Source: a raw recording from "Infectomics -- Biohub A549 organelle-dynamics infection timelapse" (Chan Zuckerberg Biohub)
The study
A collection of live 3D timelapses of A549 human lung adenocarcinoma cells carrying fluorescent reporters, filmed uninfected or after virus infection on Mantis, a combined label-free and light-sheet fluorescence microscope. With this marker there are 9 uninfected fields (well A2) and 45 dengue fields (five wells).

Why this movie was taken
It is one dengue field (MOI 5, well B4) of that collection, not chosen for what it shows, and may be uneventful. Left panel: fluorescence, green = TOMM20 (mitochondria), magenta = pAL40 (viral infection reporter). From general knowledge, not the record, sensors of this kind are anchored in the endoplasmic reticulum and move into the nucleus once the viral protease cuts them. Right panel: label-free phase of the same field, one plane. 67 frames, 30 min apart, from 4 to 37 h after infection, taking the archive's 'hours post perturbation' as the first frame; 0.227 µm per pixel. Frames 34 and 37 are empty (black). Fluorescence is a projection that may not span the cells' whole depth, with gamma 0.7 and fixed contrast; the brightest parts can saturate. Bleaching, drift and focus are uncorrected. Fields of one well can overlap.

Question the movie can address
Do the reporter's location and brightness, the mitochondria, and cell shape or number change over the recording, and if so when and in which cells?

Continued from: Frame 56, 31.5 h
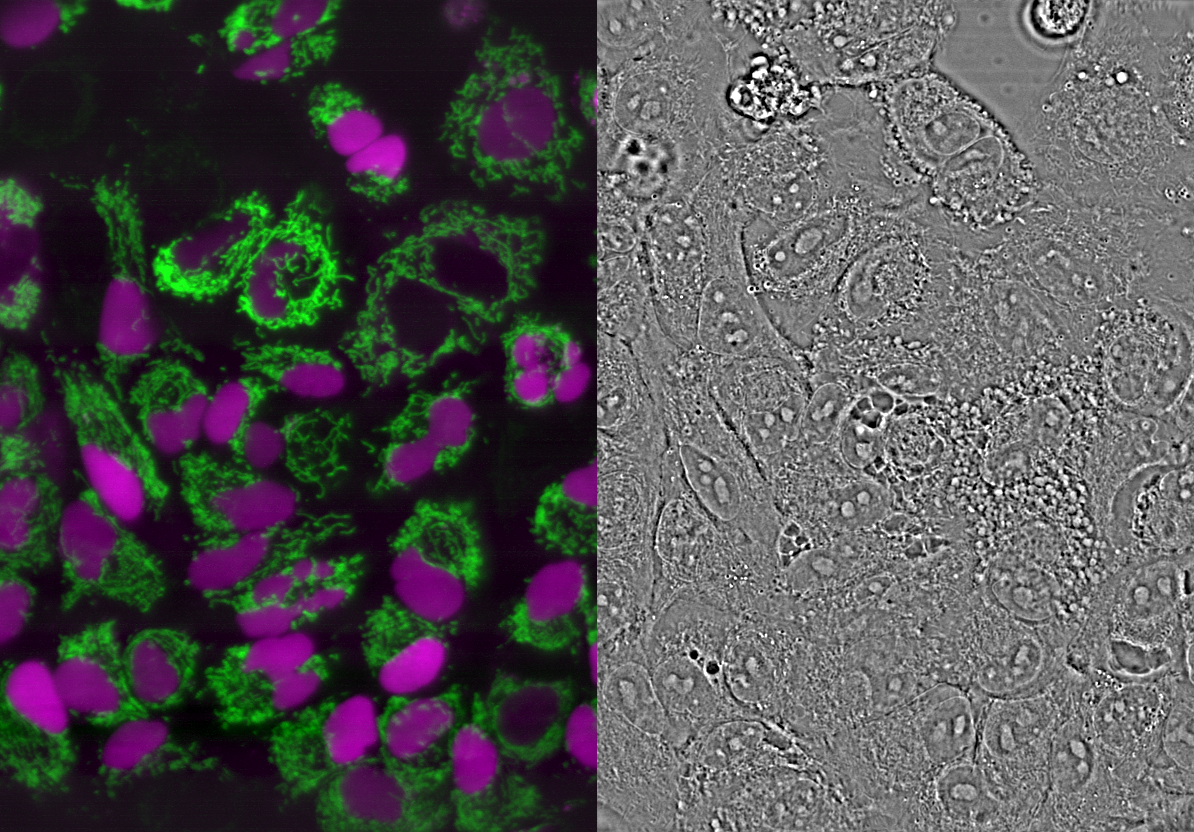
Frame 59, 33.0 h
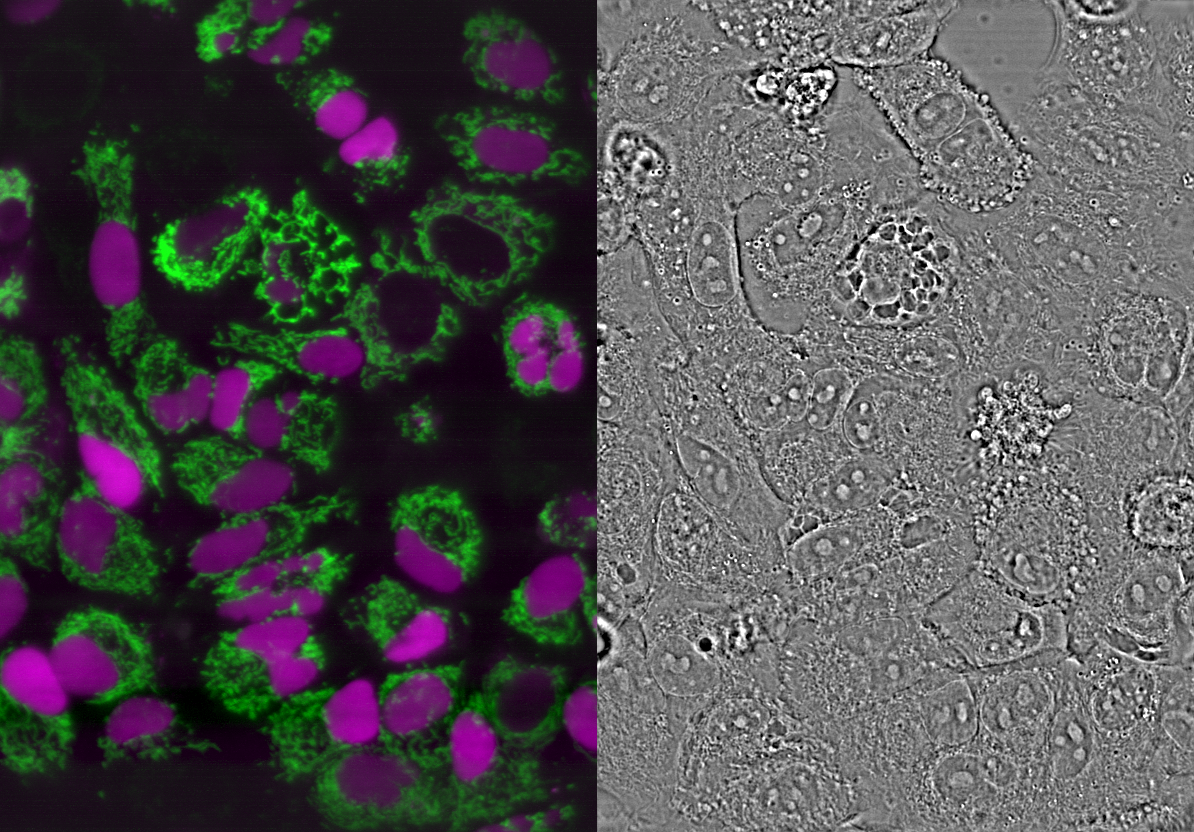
Death and division now run side by side in this sheet. A lower-left cell with a modestly reporter-positive nucleus and a ring of TOMM20-labelled mitochondria loses both signals by 32 h as it collapses into a refractile body; only debris remains and no daughters form, so death is likely. A vesicle-rich cell right of centre keeps its filled, lobed nucleus until 32.5 h, then contracts within 30 min into a blebbed mass with no clear nuclear reporter and only a scrap of mitochondria. Death is probable there too, but the 20 h cell that looked similar proved to be dividing.

The upper-right ring-shaped daughter, dark-nucleused when it was born at 13.5 h and filling slowly since, now divides: it rounds on retraction fibres at 32 h, dispersing its reporter, and both of its daughters have refilled nuclei by 32.5 h. The reporter state of a lineage is therefore not fixed; once a soluble pool exists, it is passed on.

Vacuolation again proves reversible: the central cell clears its vacuoles by about 32.5 h and its mitochondria fill back in. Meanwhile, the right cell of the highly TOMM20-labelled pair swells with vacuoles that squeeze its mitochondria into a mesh. The central ring-shaped daughters stay dark. Both dying cells were reporter-positive, but so are most cells here, so a link is only suggestive.

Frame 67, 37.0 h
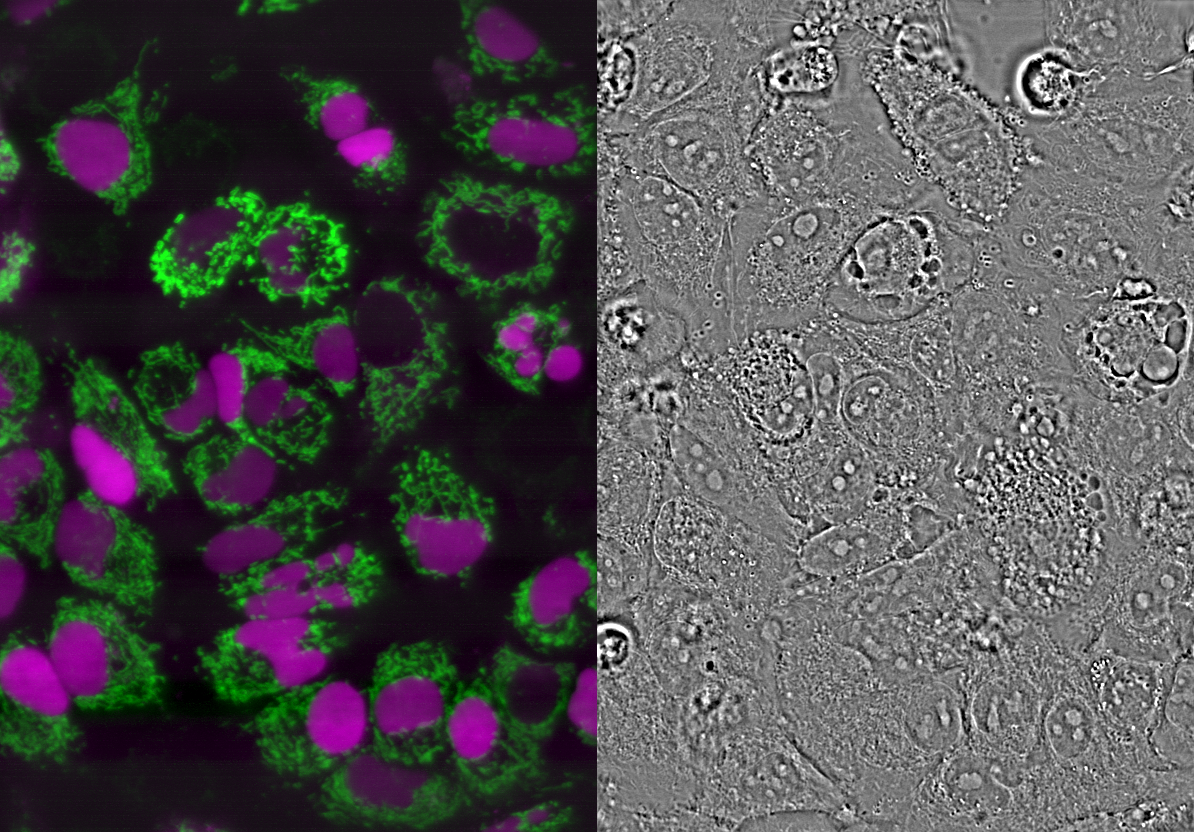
Death spreads among reporter-positive cells while most of the sheet survives. The blebbed cell right of centre is now a clear death: its last TOMM20 scrap is lost after 33.5 h and no daughters form. A cell below loses its bright nucleus and mitochondria within 30 min, leaving reporter haze, and a lower-left cell collapses by 34.5 h. Loss of both markers suggests membrane failure, perhaps after viral injury. Granules cover an intact neighbour, as settled debris or its own vesicles.

The highly TOMM20-labelled cell keeps large vacuoles through 36.5 h; they are smaller and fewer by 37 h as mitochondria refill around its nucleus, so recovery is only starting. The multilobed, long-rounded cell now swells with large vacuoles. A left-side cell retracts its tail and broadens, a motility change rather than death.

The central ring-shaped daughters remain dark and networked, while the upper-right granddaughters keep filled nuclei. Uninfected fields keep dark nuclei and lack such large vacuoles at comparable times, but they too contain some refractile dead bodies. Dengue therefore best explains the reporter change and is a plausible cause of the vacuoles, while its share of the deaths is unproven. No labelled cell clearly divides.

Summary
Dengue translates its polyprotein at the ER, where NS2B-NS3 protease could cleave pAL40 and free a nuclear reporter. At 4 h, these A549 cells hold weak, mainly cytoplasmic reporter, and TOMM20-labelled mitochondria ring or cap mostly dark nuclei. Nuclear reporter appears by about 8.5-9.5 h, is widespread by 16.5 h and persists in most labelled cells at 37 h. Onset near 8 h matches an ER-anchored sensor of this design in dengue-infected U2OS cells (PMC9640912). Three uninfected fields, all from one well, keep dark nuclei to 37 h even when cells divide, so the change fits protease cleavage, though cleavage was not measured.

Meanwhile, the cells crawl into gaps and divide, often between 4.5 and 21 h and rarely afterward (28.5 and 32 h). Mitosis disperses nuclear reporter and breaks mitochondria into short pieces; daughters usually rebuild both. Dark-nucleus mothers produced dark-nucleus daughters at 13.5 and 15.5 h, so envelope breakdown alone does not load nuclei.

From 24 h, some attached cells vacuolate and often recover. A first likely death comes by 21 h and deaths become more frequent from 27.5 h, yet most cells survive with threadlike mitochondria.

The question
Partly answered. Reporter location and brightness change clearly: mostly dark nuclei at 4 h, several filled at 10.5 h, most labelled nuclei from 16.5 h. Timing varies by cell: one upper-right ring-shaped daughter fills only from about 25 h, the central ring-shaped daughters stay dark, and a lower-right nucleus fades about five-fold between 18.5 and 29.5 h. Mitochondria change mainly during division, vacuolation or death; there is no sheet-wide collapse, and TOMM20 dims about as much in uninfected fields, so that loss is mostly bleaching. Cells divide and fill gaps early, while vacuolation and death increase late. The reporter change is best explained by dengue. Large vacuoles were not seen in the uninfected frames sampled, so infection may cause them, but uninfected fields also contain dead bodies. The labelled cells that clearly died were reporter-positive; as most cells are, the link is only suggestive.

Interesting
1. One lobed interphase nucleus leaks reporter twice, at 13.5 and 17.5 h, and refills within 30 min each time without rounding. Repeated envelope rupture is likely, and the satellite lobes left from its last mitosis may explain the weakness. Imaging every minute with cytosolic cGAS or CHMP4B markers could test it and compare rupture rates with uninfected cells.

2. The two sisters of the 4.5 h division diverge. One fills its nucleus from about 13 h and probably dies by 21 h; the other keeps bright cytoplasmic reporter around a dim nucleus and divides at 28.5 h. A dim nucleus therefore need not mean low reporter. Infection established in only one sister is plausible, from a single pair. Staining for dsRNA or NS3 after filming, with an uncleavable control, would test it.

3. Highly and ordinarily TOMM20-labelled cells form large vacuoles that clear within hours (24-27 h and 29.5-32.5 h; a third set, from 32 h, is only shrinking at 37 h), while mitochondria thin into strands and then refill. Reversible endosomal or macropinocytic swelling is plausible; I am confident of the reversibility, not the identity. Dextran uptake with ER and endosome markers, in infected, uninfected and TOMM20-unlabelled cells, could identify the compartment and test for viral, phototoxic or overexpression stress.

